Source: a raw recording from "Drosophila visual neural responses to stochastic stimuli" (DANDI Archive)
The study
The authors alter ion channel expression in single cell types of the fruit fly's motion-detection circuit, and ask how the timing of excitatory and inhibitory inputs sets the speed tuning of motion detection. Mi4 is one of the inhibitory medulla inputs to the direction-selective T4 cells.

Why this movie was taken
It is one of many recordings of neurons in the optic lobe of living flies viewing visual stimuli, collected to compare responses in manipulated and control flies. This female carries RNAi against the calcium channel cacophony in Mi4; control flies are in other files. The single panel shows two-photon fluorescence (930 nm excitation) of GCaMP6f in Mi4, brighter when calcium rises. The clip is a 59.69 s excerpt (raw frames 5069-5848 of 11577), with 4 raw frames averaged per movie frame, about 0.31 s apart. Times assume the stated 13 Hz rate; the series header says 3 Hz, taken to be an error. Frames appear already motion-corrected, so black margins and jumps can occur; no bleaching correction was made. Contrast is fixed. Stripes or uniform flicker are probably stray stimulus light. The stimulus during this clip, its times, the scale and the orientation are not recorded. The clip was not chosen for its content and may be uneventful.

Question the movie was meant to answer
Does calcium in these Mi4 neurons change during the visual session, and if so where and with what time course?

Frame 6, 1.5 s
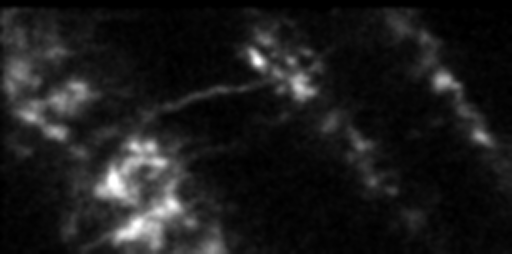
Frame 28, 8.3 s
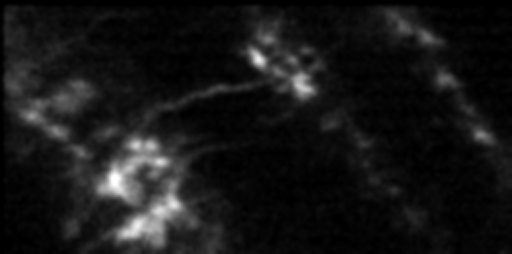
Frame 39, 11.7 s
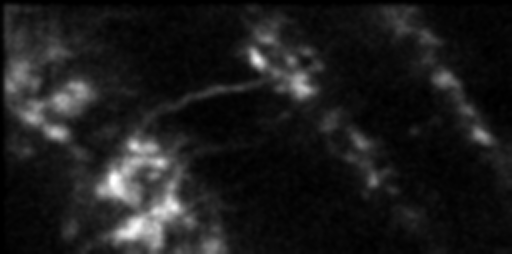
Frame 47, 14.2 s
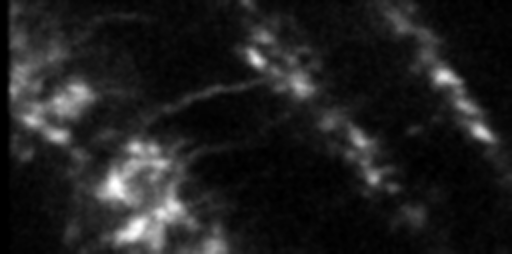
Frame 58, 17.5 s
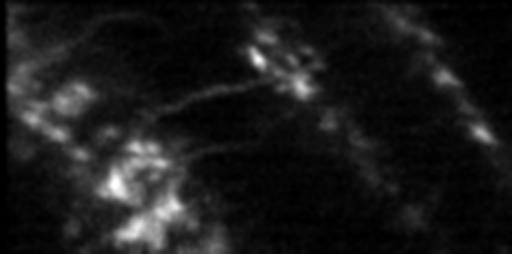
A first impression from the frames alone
Mi4 arbors in selected places brighten in all six flicker periods and dim after each. Seen: the rows and the adjoining arbor are brighter in each of six periods of stray-light flicker (starting near 0.9, 11.1, 21.2, 31.4, 41.6 and 51.7 s) and fall within about a second of each end. The nearer row reaches more than twice its previous level. Known: Mi4 responds to light increments with sustained depolarisation. Inference: stimulus-driven calcium survives in these cells despite RNAi against cacophony, so other channels, residual cacophony or other calcium sources would carry it. Movement evoked by the stimulus shares the timing and is not excluded.

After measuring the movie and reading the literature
Mi4 neurons brighten during each visual flicker period
In one fly whose Mi4 neurons carry a knockdown construct against a calcium channel, two rows of Mi4 branches brighten by about 1.5 to 2.6 times in six of six five-second flicker periods; this is best read as an ordinary visual response and does not show which calcium channels are involved.

Two tests that would settle cause cannot be run here: alignment to the stimulus log and a calcium-insensitive red marker. Knockdown strength is also unmeasured. So what follows is a description of one fly with a likely cause.

Mi4 is a columnar inhibitory neuron feeding T4. In this fly, with RNAi against cacophony, stray light in the dark background switches on for 5 s about every 10.15 s, first at 0.90 s, giving a timing signal independent of the neurons. Both beaded rows brighten in 6 of 6 periods: near row 2.0-2.5 times, far row 1.5-2.6 times. The rows half-fall within about a second of flicker end; the left arbor rises less and can fall later. The bright lower cluster barely changes. Sets of six random onsets rarely give such means (p<0.001). The right part of the upper cluster, unmentioned by the first reader, falls in 6 of 6, but the cluster as a whole is less consistent.

Movement is the main rival. Against a calcium reading, regression on all frames removes the first period's rise in both rows, vertical shift correlates with row brightness, and the far row has a 2.2 px residual offset. But that regression also absorbs any response that shares the movement's timing. Fitted on flicker-free frames only, it leaves rises of at least 1.5 in 6 of 6 periods for both rows, and in the third period the rows rise with almost no shift. The neurite and lower cluster stay steady. A tilted focus change is not excluded. Some brightness also varies without flicker, at 17-21 and 48-50 s. Averaging, smoothing and display scaling could not produce this; the excerpt covers about 7% of the recording.

Five other flies share the flicker rhythm. Two brighten in all complete periods (RNAi 2866; control 3341, with strong motion), one control (2513) dims, and two RNAi flies are unlocked or mixed. Brightening is therefore not general, and no genotype effect is testable.

Visually driven Mi4 calcium is the best explanation, about 85%. It is expected: Mi4 voltage correlates positively with luminance (PMC8891015). The first reader's channel inference is untested: residual cacophony, other channels, other sources and weak knockdown all fit. The dataset was made to measure altered dynamics in manipulated cells (abstract), so a surviving response is presupposed; the paper could not be opened. What remains as new is small.

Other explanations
1) Movement or focus change evoked by the stimulus as main cause of the row signal, about 8%. For: all-frame regression abolishes period 1, local far-row offset 2.2 px. Against: flicker-free-fit regression leaves 6 of 6, period 3 has almost no shift, neurite and lower cluster steady. A tilted focus change is not excluded; it could also produce the dimming cluster. 2) Stray light, about 1%: background pedestal rises about 15 raw units, rows by hundreds, neighbours fall. 3) Spontaneous or state rhythm, about 5%. For: bumps at 17-21 and 48-50 s. Against: random-onset p 0.0002-0.0006, sign inverts at half a cycle. 4) Processing, about 1%: 4-frame averaging, 1 px smoothing and fixed contrast cannot produce cycles with opposite signs in adjacent places; upstream motion correction can leave jumps, but unregistered large boxes show the same rises. The excerpt is about 7% of the recording (780 of 11577 raw frames), so constancy over the session is unknown. 5) Upper-cluster dimming by surround suppression, receptive-field position or focus: cannot tell.

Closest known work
Nearest opened: PMC8891015 (passages): in vivo patch-clamp, Mi4 membrane potential positively correlated with luminance in binary white noise. Same: Mi4 driven by a varying light stimulus. Differs: voltage, no cacophony RNAi. Left as new relative to it: only that GCaMP6f signal persists in one cacophony-RNAi fly, which the unread source paper may well plot. PMC5737883 (passages) cites earlier calcium imaging finding Mi4 purely DC-sensitive. PMC8371135 (passages): opposite-sign responses and surrounds in Tm9 and CT1; other cell types. PMC7655108 and PMC13643278 (passages): cacophony as presynaptic channel, mapped by overexpression; Mi4 knockdown not in passages seen. PMC7034979 (passages): Mi4 transmitter expression. PMC13211874 (passages): L5 is the main input to Mi4. PMC9474608: not available.

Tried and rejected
Stray light (pedestal too small). Lateral motion: all-frame regression weakens the effect and removes period 1; regression fitted on flicker-free frames does not. Phase null: 46% of blocks rise at the true phase, 2-8% at three others. Random-onset null. Row-stripe standard deviation was uninformative as a flicker measure; frame-to-frame background variation was used. Genotype comparison cannot be run: two controls disagree in sign and stimuli are unknown. Guessed ids of related papers were unavailable.

